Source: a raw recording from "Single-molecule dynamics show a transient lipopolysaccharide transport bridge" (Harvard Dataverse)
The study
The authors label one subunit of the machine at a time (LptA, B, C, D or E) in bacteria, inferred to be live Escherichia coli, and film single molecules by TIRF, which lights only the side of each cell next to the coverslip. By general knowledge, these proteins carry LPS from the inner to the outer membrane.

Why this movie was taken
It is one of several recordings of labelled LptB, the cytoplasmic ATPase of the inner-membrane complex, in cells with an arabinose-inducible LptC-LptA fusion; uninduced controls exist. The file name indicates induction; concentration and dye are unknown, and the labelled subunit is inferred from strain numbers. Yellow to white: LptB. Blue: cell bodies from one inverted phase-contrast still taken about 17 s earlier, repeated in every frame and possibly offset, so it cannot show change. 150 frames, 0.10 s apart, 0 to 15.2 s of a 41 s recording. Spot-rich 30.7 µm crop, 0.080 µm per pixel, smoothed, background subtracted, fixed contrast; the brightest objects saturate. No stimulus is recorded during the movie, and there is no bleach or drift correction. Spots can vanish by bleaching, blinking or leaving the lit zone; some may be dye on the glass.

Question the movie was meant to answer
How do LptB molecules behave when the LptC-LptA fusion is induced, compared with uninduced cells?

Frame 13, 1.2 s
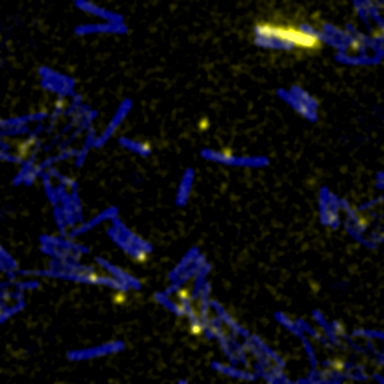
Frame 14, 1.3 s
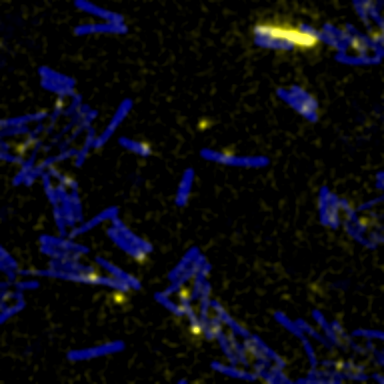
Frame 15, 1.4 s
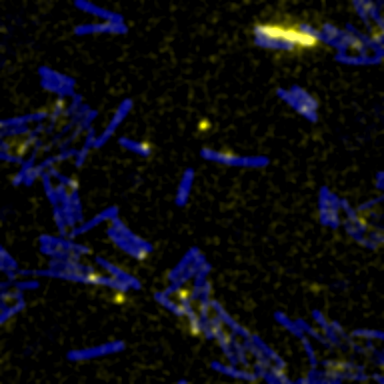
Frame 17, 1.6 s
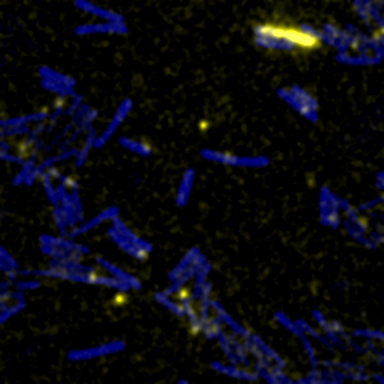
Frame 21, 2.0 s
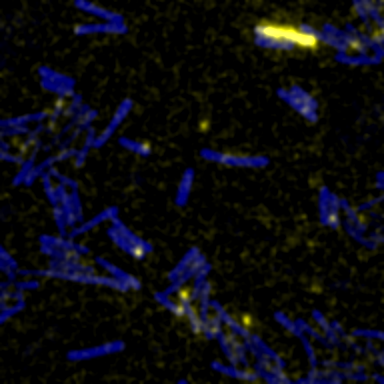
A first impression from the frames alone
LptB seems to repeat the same half-micrometre step between the same two places. Frames: the signal begins at nearly the same start point at 8.7 s and 14.3 s, and ends at nearly the same end point, about 0.6 µm away, at 9.1 s and 14.7 s. At 1.3-1.6 s it also alternated near the end point. The notes treat these as separate moves by a mobile molecule. Inference: free diffusion should not retrace one path, so this may be two preferred sites (two complexes exchanging one LptB), a confined track, or two fixed flickering dyes whose summed peak appears to slide.

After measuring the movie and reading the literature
LptB spot wanders; it does not retrace steps
A blinking fluorescent LptB spot in a bacterial cell appears twice at nearly the same place, but then takes different routes to different end points, as a molecule diffusing in a small strip of membrane would.

Two things could not be tested: the full 41 s recording (15.2 s supplied) and the source paper's text. This report concerns one LptB spot in one movie.

LptB is the ATPase of the inner-membrane LPS transporter. Does this spot repeat one half-micrometre step between two fixed places, as if two complexes exchanged an LptB?

The spot is real, above background in 64 of 150 frames and grouped into eight bursts. Two of the eight share a starting place to within 0.02-0.10 um, but their middles differ by 0.36-0.49 um and their ends by 0.26-0.35 um, against an error near 0.04 um. The reader's own refutation criterion is met. The shared start is also unremarkable: 68-81% of simulated confined-diffusion runs contain an equally close pair.

Positions form one cloud with intermediates. With equal free parameters, a moving spot beats two fixed emitters in 59 of 62 frames, or 54 of 62 using the reader's sites; synthetic fixed emitters reverse the outcome. Slow jumping between two points predicts an across-axis spread of 0.31 px, against 1.83 px seen. Two broad overlapping zones cannot be excluded. Displacements match confined diffusion at about 0.2-0.3 um2/s.

Several measurements sit less comfortably. Three of eight bursts start at the far left, which simulation gives in 0-3% of runs. Rightward bias reaches p 0.016 or vanishes (p 0.91) depending on how bursts are split. A few frames are wide, and the moving-spot residual remains above empty-frame noise. So a left-hand entry or retention site keeps about 15%; it was noticed after the fact.

Mobile LptB spots occur in five of five other movies, induced and uninduced; retraced pairs number 0-3 per movie, never above chance. Induction has no demonstrated role.

Could processing have made it? Smoothing and enlargement can merge close emitters, and the 100 ms exposure averages motion; both would produce sums of fixed images, which fit worse. TIRF projects a curved surface in a crowded group, so neighbouring cells and several molecules cannot be separated. Showing selected frames made two wandering paths look like one repeated step.

Seen: a blinking, moving spot. Untested: molecule number, cause of dark gaps, binding, and confinement by the cell edge, though cloud axis (34 degrees) and edge direction (27-44 degrees) agree. Best explanation, about 75%: ordinary confined diffusion of LptB. The nearest opened paper reports confined TonB in the same membrane; nothing new is established.

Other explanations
1. Two fixed flickering emitters (about 2%), including exchange faster than the 100 ms exposure, which gives the same sum of two fixed images. With equal free parameters the moving spot wins in 59 of 62 frames against the best-fit sites and 54 of 62 against the reader's own sites; residuals 5.34M v 8.87M and 9.43M. The first test, 61 of 62, gave the moving spot one more parameter. Positive control: with synthetic independent emitters on real empty frames, fixed sites win in 61 of 62.
2. One molecule jumping slowly between two fixed sites (about 2%). Synthetic across-axis sd 0.31 px against 1.83 real; residuals nearly equal there (4.35M fixed, 4.22M moving), unlike here. Three fixed sites (7.30M) lose in 58 of 62. Two broad, overlapping zones (sd 2.5 px or more) are not excluded (28 of 60 detected).
3. Directed motion or a narrow track (about 6%). Five of 8 bursts net rightward, 3 leftward; p 0.016-0.91 by splitting. Lag drifts are positive, 0.05-0.23 um, but overlapping.
4. Preferred left-hand entry or retention site with diffusion around it (about 15%). For: 3 of 8 bursts start far left, 0-3% in simulation; f139-141 linger. Against: post hoc, no separate mode, one spot. Molecules coming into view from the left of the rod would look the same.
5. Stage drift: excluded by static spots.

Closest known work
Nearest opened: PMC5147803 (Lill 2016; selected passages): TonB tracked as single molecules in the E. coli inner membrane is confined to a radius of 0.27 um. Same: confined lateral motion of an inner-membrane protein. Differs: protein, tag, ms time scale, D 5.4 um2/s. Left as new: nothing established, only one LptB spot doing the same kind of thing.
PMC10842706 (source; not openable): same data, content unchecked.
PMC11898776 (opened, passages): cites the source for single-molecule detection of Lpt bridges; tracks bulk LPS export, not LptB.
PMC11458178 (opened, passages): LptB2FG/LptB2FGC in vitro conformations; no match for tracking.
PMC13742822 (short 1,786-character entry, no match): structure.
No search returned LptB exchanging between two sites.

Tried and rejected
Fixed two- and three-site fits, synthetic controls, equal-parameter refit: fixed sites rejected. Two-cluster mixture: not preferred; weak power for broad zones. Width growth mid-step: not seen in most middle frames; wide frames at the cloud's ends. Direction: depends on splitting. Retrace against chance in six movies: none above chance. Drift: negligible. Simulated retracing at D 0.115 um2/s gave at least one pair in 6, 19 and 32% of runs at 1.6, 2.5 and 3 px; that D is below the better match of 0.2-0.3. Discarded: first noise threshold, whose 'empty' boxes held spots; a check failed on an import. Could not run: full 41 s recording, dye-only or fixed-cell control, reading the source paper.

